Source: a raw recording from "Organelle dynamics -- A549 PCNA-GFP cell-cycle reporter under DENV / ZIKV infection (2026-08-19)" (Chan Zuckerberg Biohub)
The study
Live A549 human lung adenocarcinoma cells, endogenously tagged with PCNA-GFP, were left uninfected or infected with Dengue or Zika virus at MOI 5 (70,000 cells seeded per well) and imaged in 3D on the mantis correlative label-free and light-sheet microscope.

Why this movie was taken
It is one of 25 fields of the uninfected control, for comparison with the infected wells; it was not chosen for what it shows and may be uneventful. Left: PCNA-GFP fluorescence (white), a reporter of DNA replication foci and S phase. Right: label-free phase of the same field, one plane. There are 67 frames, 30 min apart, from 5 h to 38 h after the other wells were infected; 0.227 µm per pixel. Fluorescence is a projection that may not span the cells' whole depth, reduced in size, with gamma 0.55 and fixed contrast; the brightest parts can saturate. Bleaching, drift and focus are uncorrected. No channel reports infection, and the predicted nucleus and membrane channels are not shown. Fields of one well can overlap, so they are not independent replicates.

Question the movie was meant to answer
How do the PCNA signal, cell cycle and appearance of uninfected cells behave over this period, as a baseline for the infected wells?

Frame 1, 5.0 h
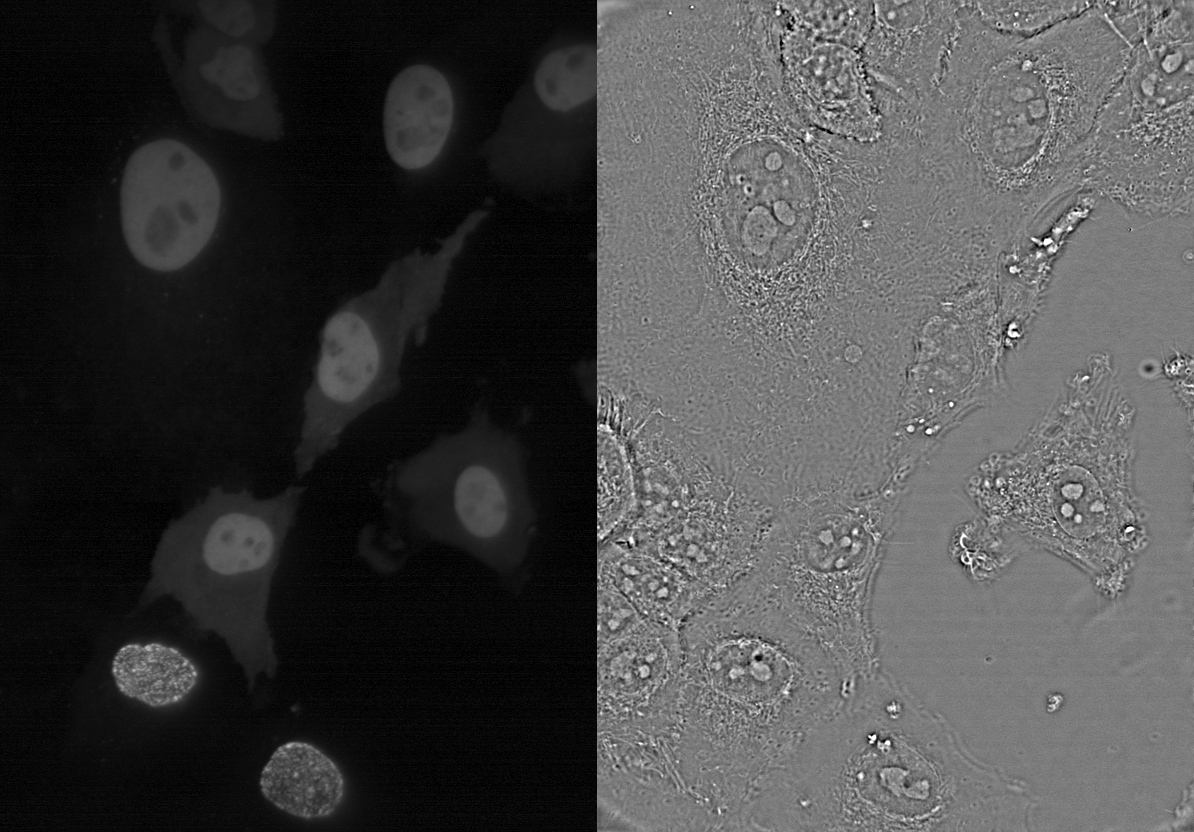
These are uninfected A549 lung carcinoma cells, caught at different stages of an unsynchronised cell cycle. PCNA is the sliding clamp that encircles DNA and tethers polymerases at replication forks. Outside S phase it is mostly free in the nucleoplasm; during S phase it gathers into replication foci, whose pattern shifts from many fine foci early, to nuclear-rim and perinucleolar sites, to fewer large ones late. PCNA-GFP can therefore time S phase here, giving the baseline against which Dengue or Zika effects will be judged.

Two neighbouring cells at the colony's lower end are replicating DNA: their nuclei are packed with PCNA foci, probably in early to mid S. The other labelled nuclei hold diffuse PCNA that spares the nucleoli, so they are in G1, G2 or arrest, which one frame cannot separate. Several smaller, tapered cells also carry PCNA in the cytoplasm, while a very large, flat cell shows it almost only in its big nucleus; that cell may be polyploid. A cluster of cells clear in phase has no detectable PCNA-GFP, perhaps through low expression, lack of the tag or lying outside the projected depth. The cells are spread and adherent, bordering open substrate, and none is visibly in mitosis.

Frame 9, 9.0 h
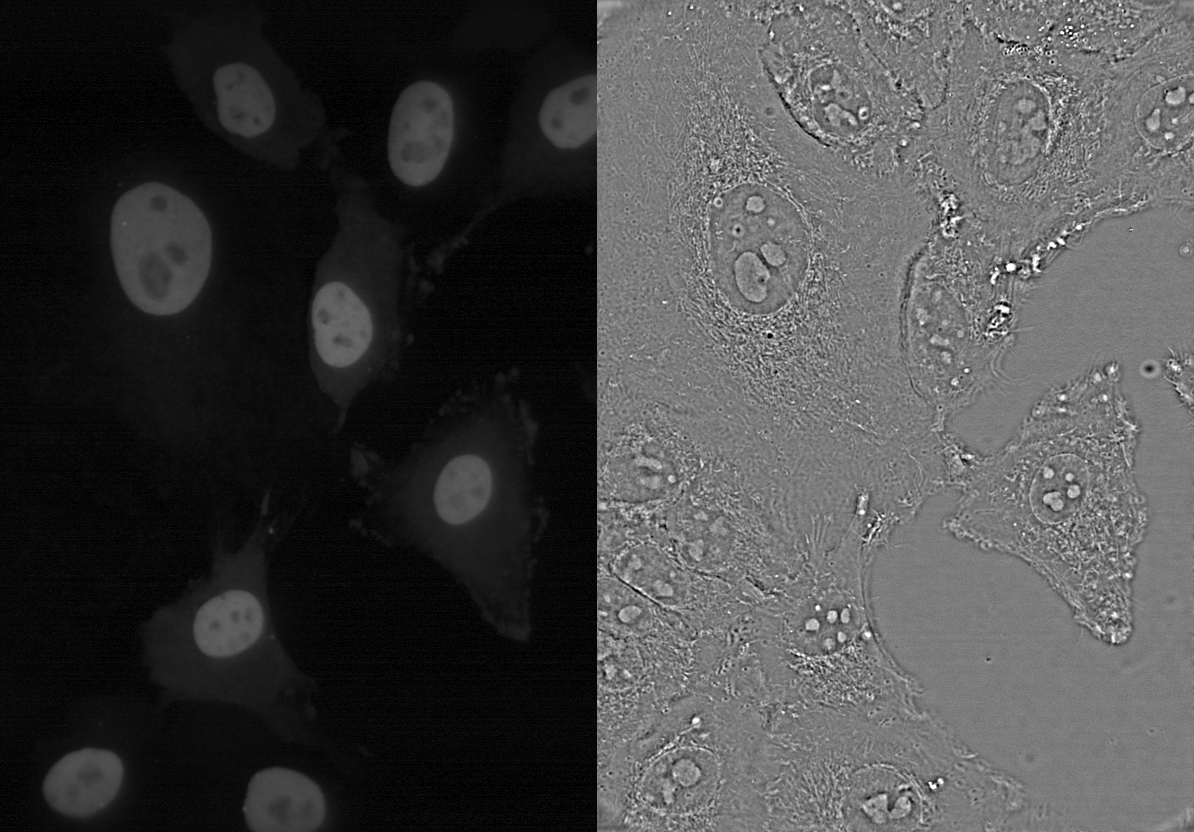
The two replicating cells finish S phase and enter G2. Their fine PCNA foci coarsen into fewer, larger clusters by 7.5 h, as expected when replication moves into late-replicating heterochromatin. The cell nearer the unlabelled cluster has lost its foci by 8.5 h, while its neighbour keeps a few until then and is diffuse by 9.0 h. The nucleoli now stand out as gaps in an even nucleoplasmic pool, so the clamps have probably been unloaded (known to require the ATAD5 complex) rather than destroyed. Finishing within about four hours suggests that these cells were in mid S at 5.0 h, not early S as I allowed.

No other labelled nucleus forms foci, so those cells remain in G1, G2 or arrest, and none visibly divides. Meanwhile the isolated cell spreads, fringed by small PCNA-containing protrusions, and the cell sheet's margin meets it from about 7.5 h, splitting the open substrate.

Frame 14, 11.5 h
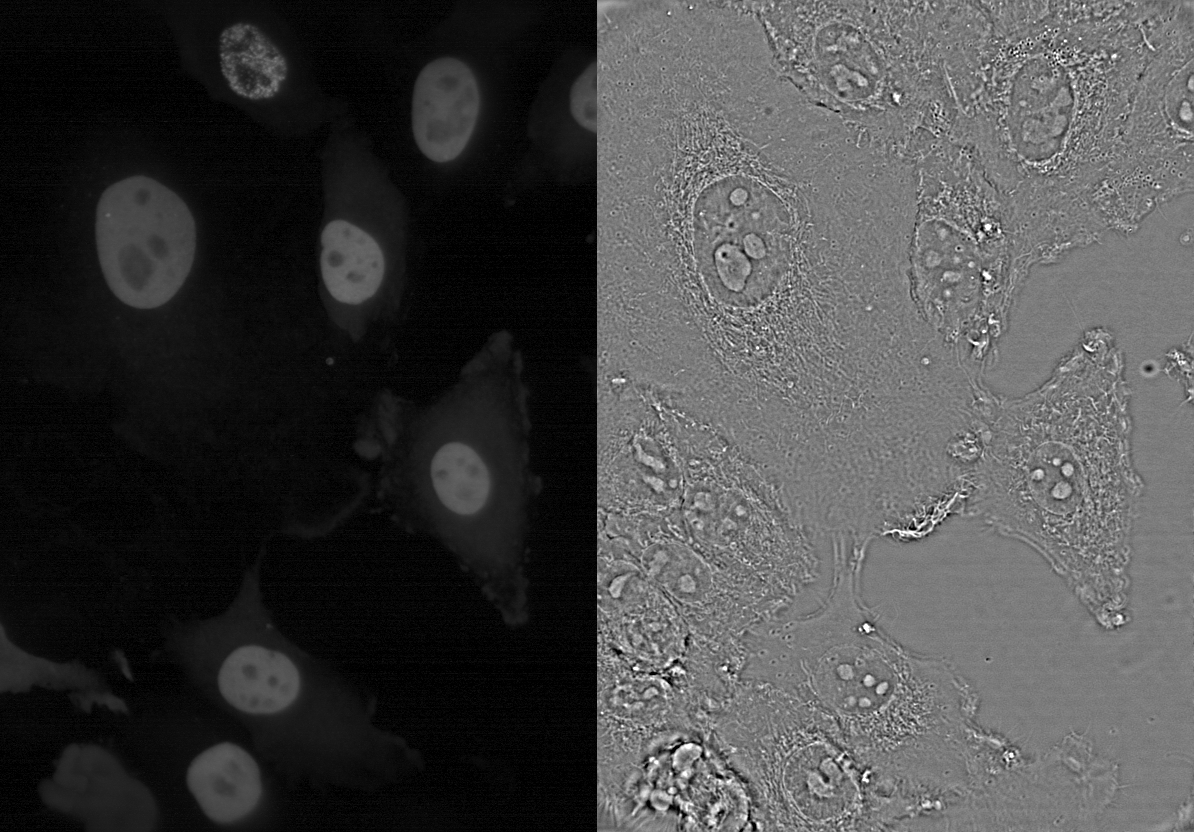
The cells now show both ends of the cycle: one enters S phase while another leaves G2. In the uppermost labelled cell, PCNA is diffuse at 9.5 h, faintly uneven at 10.0 h and clearly gathered into foci from 10.5 h, as clamps load onto newly fired origins. This places that cell in late G1 earlier.

The cell that lost its replication foci by 8.5 h has probably entered mitosis after about 2.5 h in G2. At 11.0 h its PCNA no longer fills a sharp nucleus but spreads through the cell, as expected once the nuclear envelope breaks down; by 11.5 h the cell is contracted and strongly blebbed. Early death could look similar, so daughters with PCNA-filled nuclei would be the test. Its neighbour, which finished S phase slightly later, remains in interphase.

The elongated cell extends a tail toward the isolated cell, then withdraws it by 11.5 h, while a ruffled sheet margin still bridges the gap, so contacts here are being remodelled.

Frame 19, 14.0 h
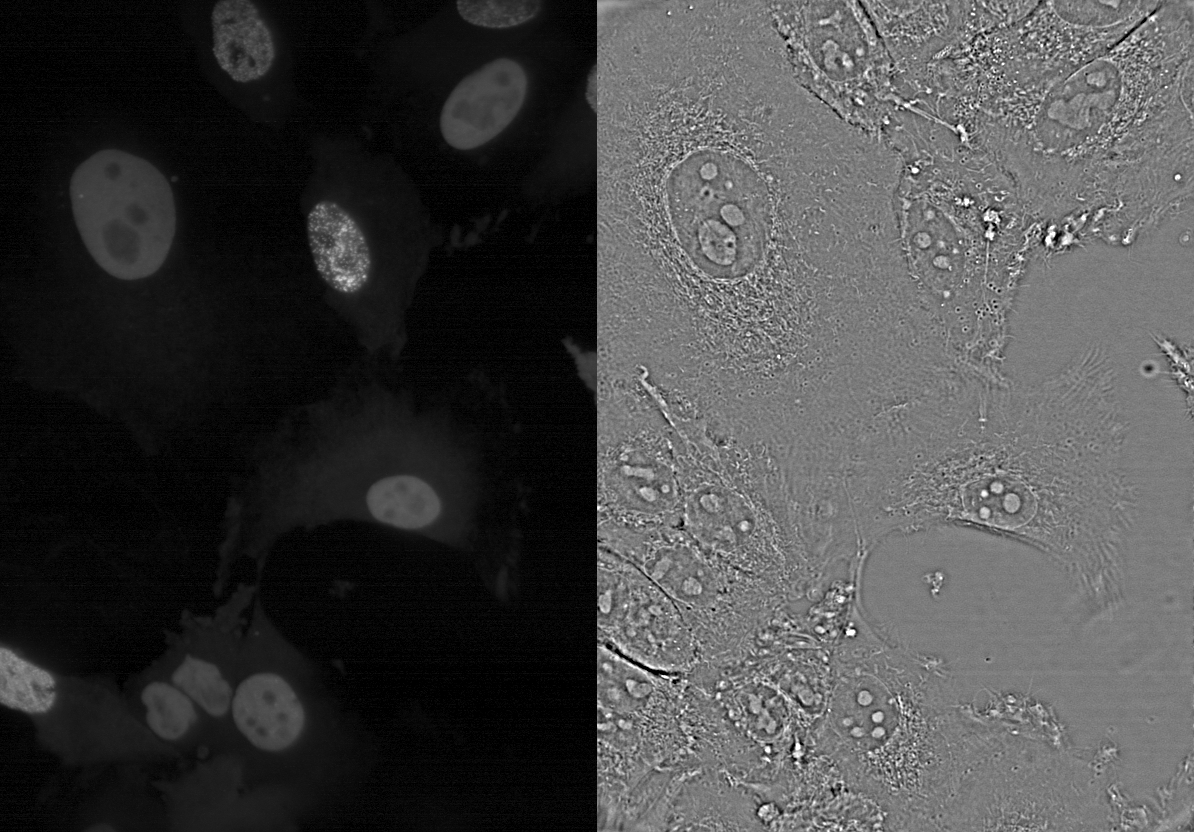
Two more cells start replicating their DNA while the original replicating pair complete mitosis. The right-edge cell has diffuse PCNA at 11.5 h and foci from 12.0 h. The elongated cell beside the very large one is diffuse at 13.0 h, faintly granular at 13.5 h and full of foci at 14.0 h, so it was in late G1 and origin firing spread through its nucleus within about an hour. The uppermost cell is still in S phase, and nuclei already replicating appear at the top and left edges by 13.0 h.

The first mitotic cell did divide: at 12.0 h two adjoining, blebbing daughters lie in its place, each with a PCNA-filled nucleus, which rules out early death. Its neighbour rounds up at 12.0 h, about 3 h after its foci vanished, with PCNA released through the cell. At 12.5 h a cleft crosses it; at 13.0 h the upper part holds two newly PCNA-filled nuclei inside one blebbing outline, while a second PCNA-containing body spreads at the margin below. The two nuclei could be one binucleate product of an irregular division, or sisters pressed together.

The formerly isolated cell polarises, fanning out a broad lamella while its nucleus sits near a smooth concave edge, probably under actomyosin tension.

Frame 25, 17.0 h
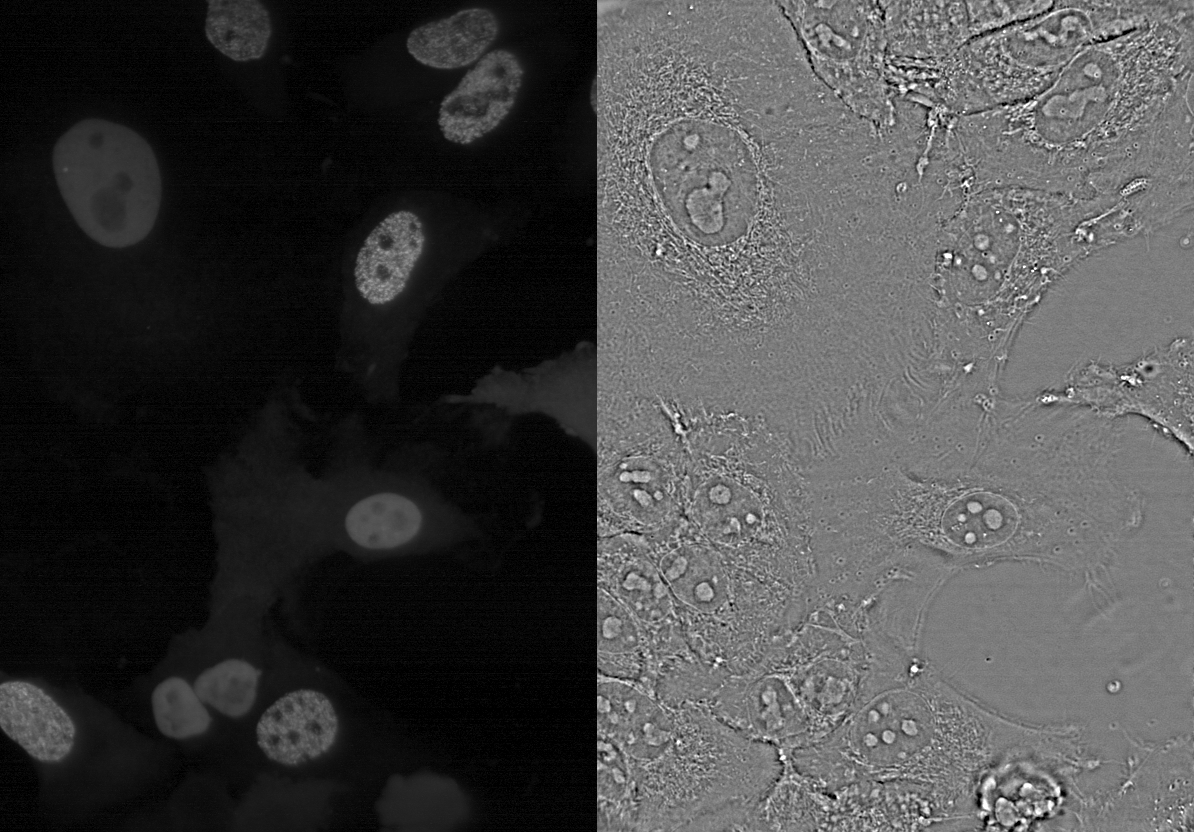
Two more cells cross from G1 into S phase. The labelled cell beside the two small post-mitotic nuclei loads PCNA first, diffuse at 14.0 h and full of foci at 14.5 h. The upper cell with large nucleoli is granular at 15.0 h and densely packed with foci by 15.5 h. In the elongated cell, patchy PCNA clusters give way to fine foci throughout the nucleus by about 15 h, probably as more origins fire. The uppermost cell still has foci after at least 6.5 h, though it is sliding out of the field. The very large cell and the formerly isolated cell remain diffuse.

The two small nuclei stay adjacent and free of foci, consistent with early G1, though separate daughters are still unproven.

At the lower margin, a nucleus with diffuse PCNA is glimpsed until 15.5 h; the cell then rounds up at 16.0 h and is blebbed by 17.0 h, with PCNA spread through its visible body. Loss of the nuclear boundary favours mitosis, though early death is possible. At the right edge, a blebbed cell flattens after 14.5 h and extends a pointed lamella. The formerly isolated cell shifts its protrusion toward the lower group, so its polarity was transient.

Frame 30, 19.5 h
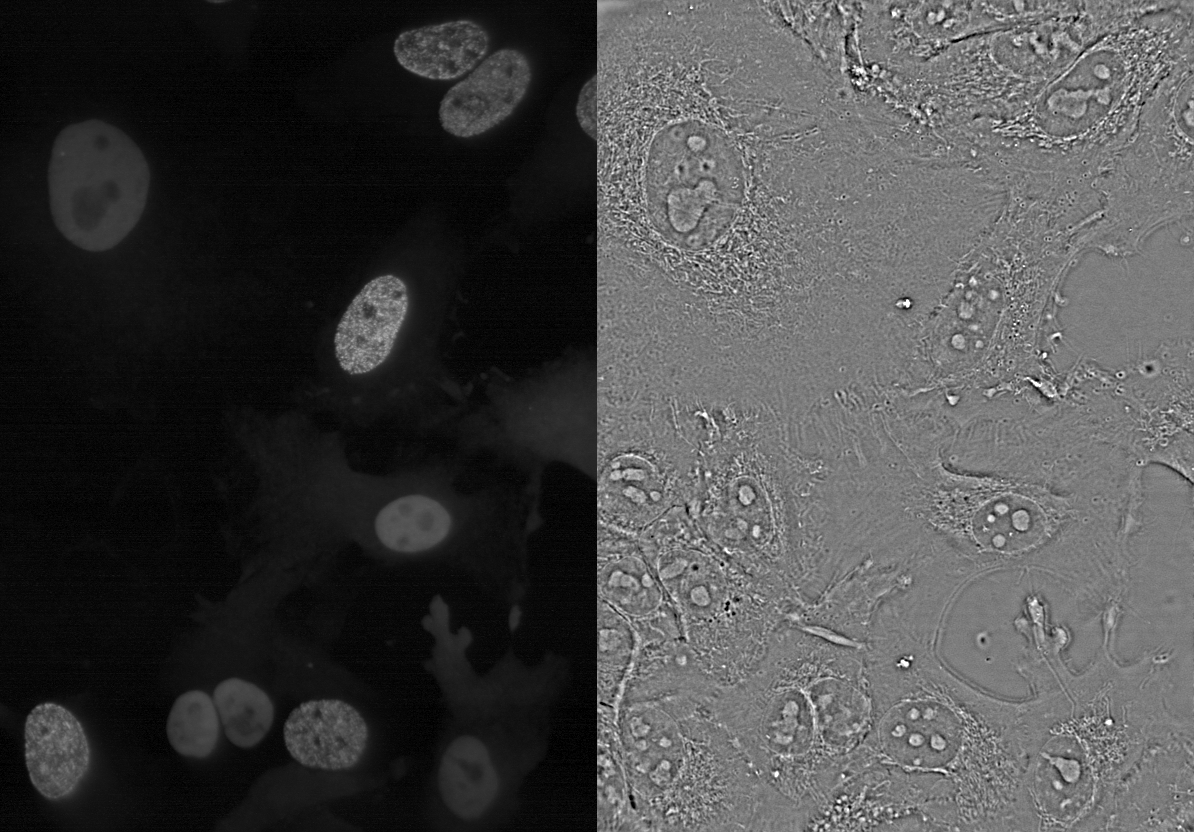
The rounded cell at the lower margin has probably completed mitosis, which now fits better than early death. It re-spreads by 17.5 h and pushes out lobed protrusions at 18.0 h. By 18.5 h its body holds a diffuse PCNA-filled nucleus, which by 19.5 h is distinct around a nucleolus-shaped gap. Envelope reassembly and nuclear import would explain this, placing it in early G1. A second rounded body at the very margin at 17.5 h may be its sister, but division itself is unproven. Its branching protrusion enters the open substrate, which neighbouring cells also narrow.

The replicating cells are still in S phase, but the uppermost one, in S since about 10.5 h, leaves the field by 19.5 h with foci still present, so the end of its S phase cannot be read here. The elongated cell keeps dense, fine foci at 19.5 h, at least 5.5 h after starting, while its nucleus moves toward the formerly isolated cell, so it migrates while copying DNA. The top-edge cell that entered the field by 13.0 h has patchier, partly rim-associated foci, suggesting mid-to-late S.

The two small post-mitotic nuclei become smoother and remain diffuse six hours after reappearing, consistent with continuing G1. The formerly isolated cell, also diffuse, withdraws part of its broad lamella.

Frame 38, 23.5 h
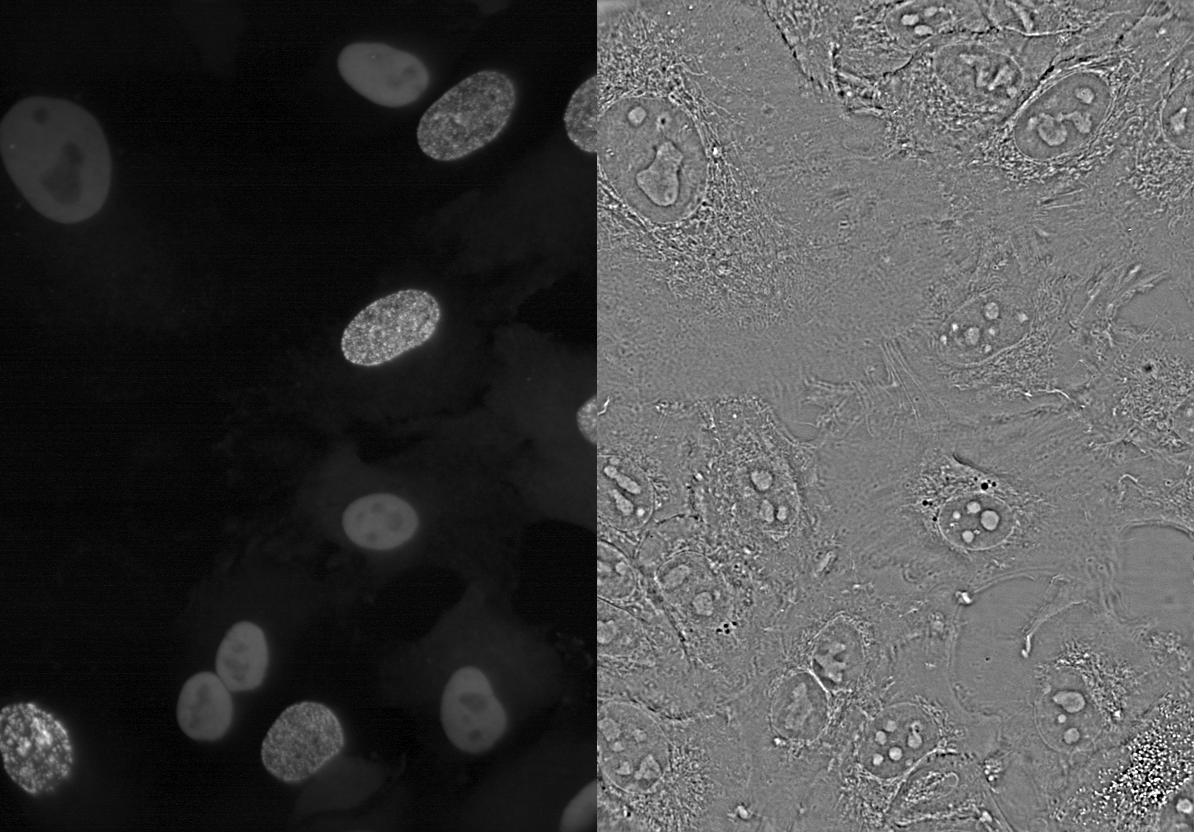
The top-edge cell finishes S phase, showing its late stages in full. Its PCNA foci become large clusters at 21.0-21.5 h, shrink to scattered spots at 22.0 h and are almost gone by 22.5 h, leaving an even pool as late-replicating heterochromatin is completed and clamps unload. It was already replicating when it entered the field at 13.0 h, so its S phase lasted at least 9 h; it is now in G2. The original uppermost cell reappears as a sliver at the top margin around 21.0-22.0 h with foci still present, so it has spent at least 11 h in S.

Another cell enters S phase at the right edge: its nucleus is diffuse at 21.5 h, granular by 22.5 h and full of foci at 23.5 h. The right-edge cell that began at 12.0 h slides back into view still replicating. The replicating cell at the lower left edge has reached late S, with coarse, bright clusters by 23.5 h. The elongated and large-nucleolus cells and the cell beside the small post-mitotic nuclei keep finer foci, so they remain in S.

The two post-mitotic nuclei shift relative to each other but stay diffuse about 10 h after reappearing, so G1 is long or they have paused. The lower-margin cell turns its branched protrusion into a broad lamella, while its nuclear PCNA brightens without foci, probably through continued import or synthesis in G1. The very large cell has shown no replication foci for 18.5 h, which favours arrest or a prolonged gap phase.

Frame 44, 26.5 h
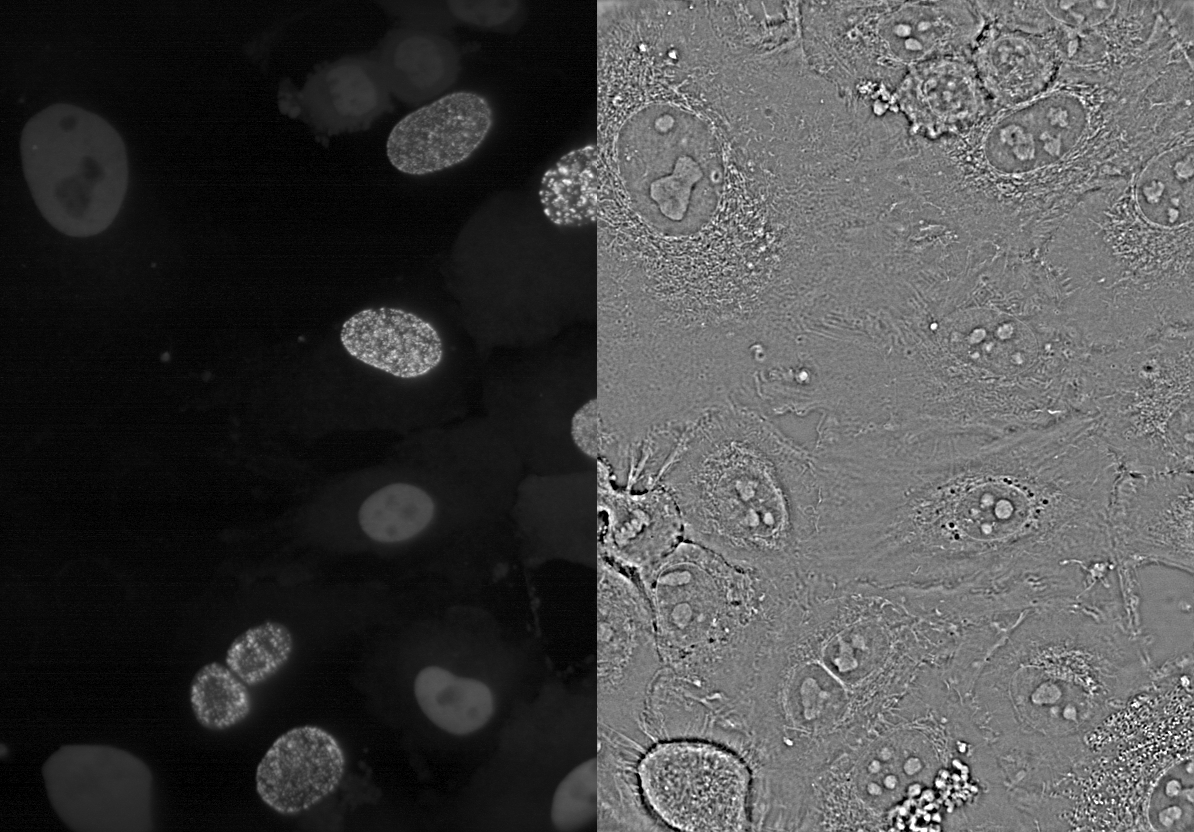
The top-edge cell divides, so this control now contains a cell followed from the end of S phase through division. Its PCNA stays nuclear until 25.0 h, then fills the rounded cell at 25.5 h as the nuclear envelope breaks down. Two adjoining daughters appear at 26.0 h and regain faint nuclear PCNA by 26.5 h while still blebbing, so G2 lasted about 2.5-3 h. The lower-left cell repeats the sequence: late S-phase clusters shrink to specks at 24.5 h, and by 26.5 h it has rounded on retraction fibres with PCNA throughout, probably in mitosis after about 2 h of G2.

The paired post-mitotic nuclei were in a long G1, not lasting arrest: both are faintly granular at 26.0 h and full of foci by 26.5 h, about 13 h after reappearing. Such synchrony fits sister cells, or two nuclei sharing one cytoplasm. A sharp line separates them in phase, but it spans little more than their contact, with granular cytoplasm continuous beside it, so it does not prove separate cells.

The right-edge nucleus coarsens into late S. The elongated cell still replicates after about 13 h. An unlabelled cell in the cluster rounds up, while a weakly PCNA-labelled cell beside the lower S-phase cell becomes heavily blebbed; division or death remains unresolved in each.

